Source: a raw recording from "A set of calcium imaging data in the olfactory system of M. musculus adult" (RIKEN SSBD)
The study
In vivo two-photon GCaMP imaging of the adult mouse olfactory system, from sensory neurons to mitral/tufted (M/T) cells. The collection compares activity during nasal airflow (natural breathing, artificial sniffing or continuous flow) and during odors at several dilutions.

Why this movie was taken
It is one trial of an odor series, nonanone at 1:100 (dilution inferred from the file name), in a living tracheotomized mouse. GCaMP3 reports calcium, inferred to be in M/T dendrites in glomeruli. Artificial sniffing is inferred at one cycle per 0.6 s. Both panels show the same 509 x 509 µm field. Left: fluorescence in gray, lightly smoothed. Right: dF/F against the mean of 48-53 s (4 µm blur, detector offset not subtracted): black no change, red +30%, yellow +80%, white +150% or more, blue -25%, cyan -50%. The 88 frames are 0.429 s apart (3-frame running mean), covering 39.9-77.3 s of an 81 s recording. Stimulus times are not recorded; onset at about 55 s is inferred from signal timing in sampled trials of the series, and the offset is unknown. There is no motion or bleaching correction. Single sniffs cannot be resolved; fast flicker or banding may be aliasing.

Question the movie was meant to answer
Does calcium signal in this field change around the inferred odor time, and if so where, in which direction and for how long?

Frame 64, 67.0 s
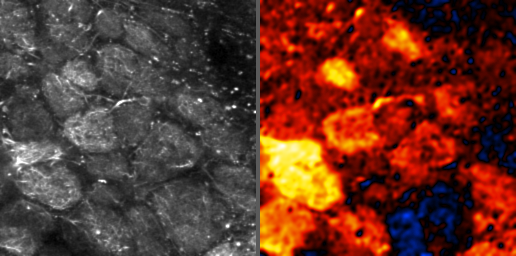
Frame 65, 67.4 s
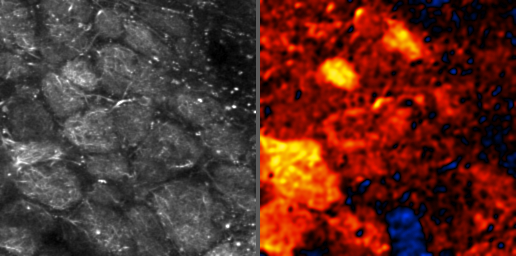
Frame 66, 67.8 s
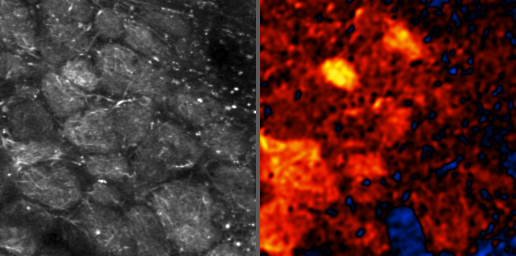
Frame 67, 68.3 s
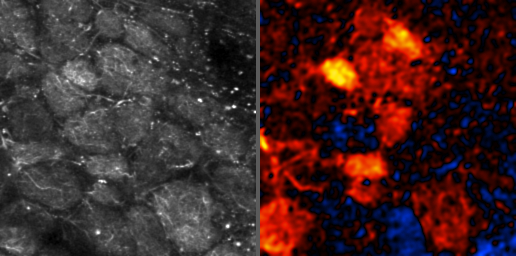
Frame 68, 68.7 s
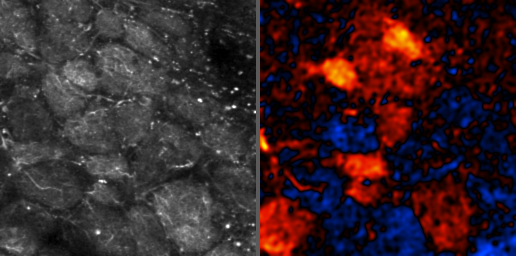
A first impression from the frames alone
The end of the response may be one abrupt switch in both directions, spread over three frames by averaging. Seen and from the notes: after 67.0 s the oval goes about 80, 50, 30, 0% and its cap about 110, 75, 45, 15%, while the off-responder goes about 12, 23, 35, 45%. Follows from the method: a 3-frame running mean turns a single-frame step into three nearly equal increments, which these sequences resemble, in both signs and at the same frames. Inference: the raw tufts may lose or gain most of their signal within one 0.43 s frame. That would make the notes' estimate of speed, and the link to GCaMP3 decay, too slow. The onset of the oval (about 50-65, 110-130, then 150% or more) has the same shape, so the described 'build-up' may also be largely filtering. A loss this abrupt would be fast for GCaMP3 and suggests active termination, undersampled sniff-locked signal, or a brief mechanical shift.

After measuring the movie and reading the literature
Odor response ends fast, not in one switch
When the odor signal ends, the brightest odor-processing clusters in one mouse's brain lose roughly two thirds of their remaining calcium signal every 0.4 seconds while a few neighbours briefly light up, and although the movie's averaging smears this over three frames, it is an ordinary fast decay that differs between clusters, not one switch.

No stimulus trace, airflow trace or unaveraged recording exists here, so the odor's end and any mechanism are inferred. What can be tested is whether the response ends in one switch. In the clearest glomeruli it does not.

The reader was right that averaging shapes the movie. Pre-odor noise in two trials has the correlation of a three-frame mean; the third is less clean. Three large increments appear between frames 64 and 67. Undoing the average, the oval's onset takes one raw frame in 3 of 3 trials, from 0 to 207-237%, so its apparent build-up is largely filtering. The small off-responder also rises in one clean step in this trial, but that pattern appears in only 1 of 3.

The falls differ. In the oval and cap, about 65-75% of the oval's remaining signal goes in one raw frame, followed by a tail. An exponential of 0.30-0.45 s beats a step in 6 of 6 traces by BIC 28-57, while 120 simulated true steps never exceeded 11. Across ten glomeruli and three trials the exponential is ahead in 30 of 30, by more than 10 in 23. The weak cases count against a wider claim: the thread-filled glomerulus scores only 4-9, and one right-edge trace scores 0. A linear ramp fits better in 9 of 30, so the exact curve is open.

Nor is the ending shared by the field. One bright glomerulus holds for about two more frames in 3 of 3 reconstructions, although one trial's fit is ambiguous; the lower-left corner takes 2.6-3 s.

Could tissue movement do this? Trial 9 moves up to 0.5 pixel, about 1 um, at the bottom of the field over these frames, and the main movie 0.22 pixel there. That is small beside glomeruli 20-40 pixels wide. Bright puncta show no contrast jump at frames 64-67, and the same map of changes appears in both replicates.

The speed is ordinary. Published GCaMP decay rates of 1-5 per second include the measured 2.5, though not specifically for these dendrites. A ripple near 3.5 frames is stronger during odor than before or after in 30 of 30 traces. A 0.6 s sniff would alias to that period; if so, calcium already falls at a similar rate between sniffs.

Fast on/off kinetics in tufted cells and off-responses in mitral cells are in print. The useful result is a correction: speeds read from this averaged movie are too slow, and nothing here requires active termination.

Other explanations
1) True one-frame step in both directions (the reader's). For: off-responder in 1/3 trials; thread-filled glomerulus weak in 3/3. Against: the evidence exceeds anything from 120 injected steps in 6/6 oval and cap traces, and x78,y75 stops later in 3/3. About 6% for the falls; for rises, one-frame changes are possible but unresolved.
2) Active termination faster than the indicator. Against: tau is inside published GCaMP rates. Inhibition that simply stops firing is not excluded; nothing tests it. About 6% for termination that must be active.
3) Lateral or axial shift. For: trial 9 moves up to 0.5 px (1 um) at the bottom over these frames, main bottom 0.22 px, and puncta contrast varies by up to 0.08 after frame 67 in main. Against: those are small beside glomeruli 20-40 px wide; puncta contrast holds at 0.91-0.93 over frames 64-67 in main and 0.94-0.98 in trial 7, no jump; trials drift differently and give the same map. About 2%.
4) Sniff undersampling. Contributes the dip and rebound in the raw oval (86, 112), not the lasting fall.
5) Light or detector change. Against: opposite signs and staggered times. Under 1%.

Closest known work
Nearest: PMC4219419 (passages read), mouse bulb GCaMP: tufted cells have 'toggle-like behavior with fast on/off kinetics'; mitral cells occasionally have off-responses; no off-responses in almost 1000 external tufted cell-odor pairs. Same: fast offset, off-responses. Differs: cells, not glomerular tufts; other odors. Left as new: only the per-glomerulus timing in this field.
PMC8059884 (passages read): glutamate onto M/T dendrites returns fast in some glomeruli and slowly in others. Differs: glutamate sensor, 2 s odor.
PMC3578271 (passages read): off-responses in juxtaglomerular neurons. Differs: cell type and dye.
PMC6662826 (passages read): M/T off-period responses, excited and suppressed. Differs: cells, interneuron knockout.
PMC4630588 (passages read): GCaMP decay rates 1-5 per s; GCaMP3 decay 222-245 ms in cardiac myocytes.
PMC3610170 (passages read): M/T glomerular responses predicted by summing sniff responses; GCaMP2.
PMC6597857 (passages read): artificial inhalation, M/T GCaMP6f; passages did not cover offset after long odor.

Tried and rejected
Pure step for oval and cap. Fits without sniff ripple were poor (rms 5-6% for the oval) and were replaced. Shift. Saturation: none or 0.1% of pixels in the oval and cap in main. Exponential fits to the off-transient are uninformative because it is a pulse, so raw differences were used. Not settled: exponential against ramp. The averaged noise is correlated, so BIC was calibrated with injected steps and is not read as a probability; injected 0.4 s decays exceeded 6 in only 47%, so a weak score does not show a step.

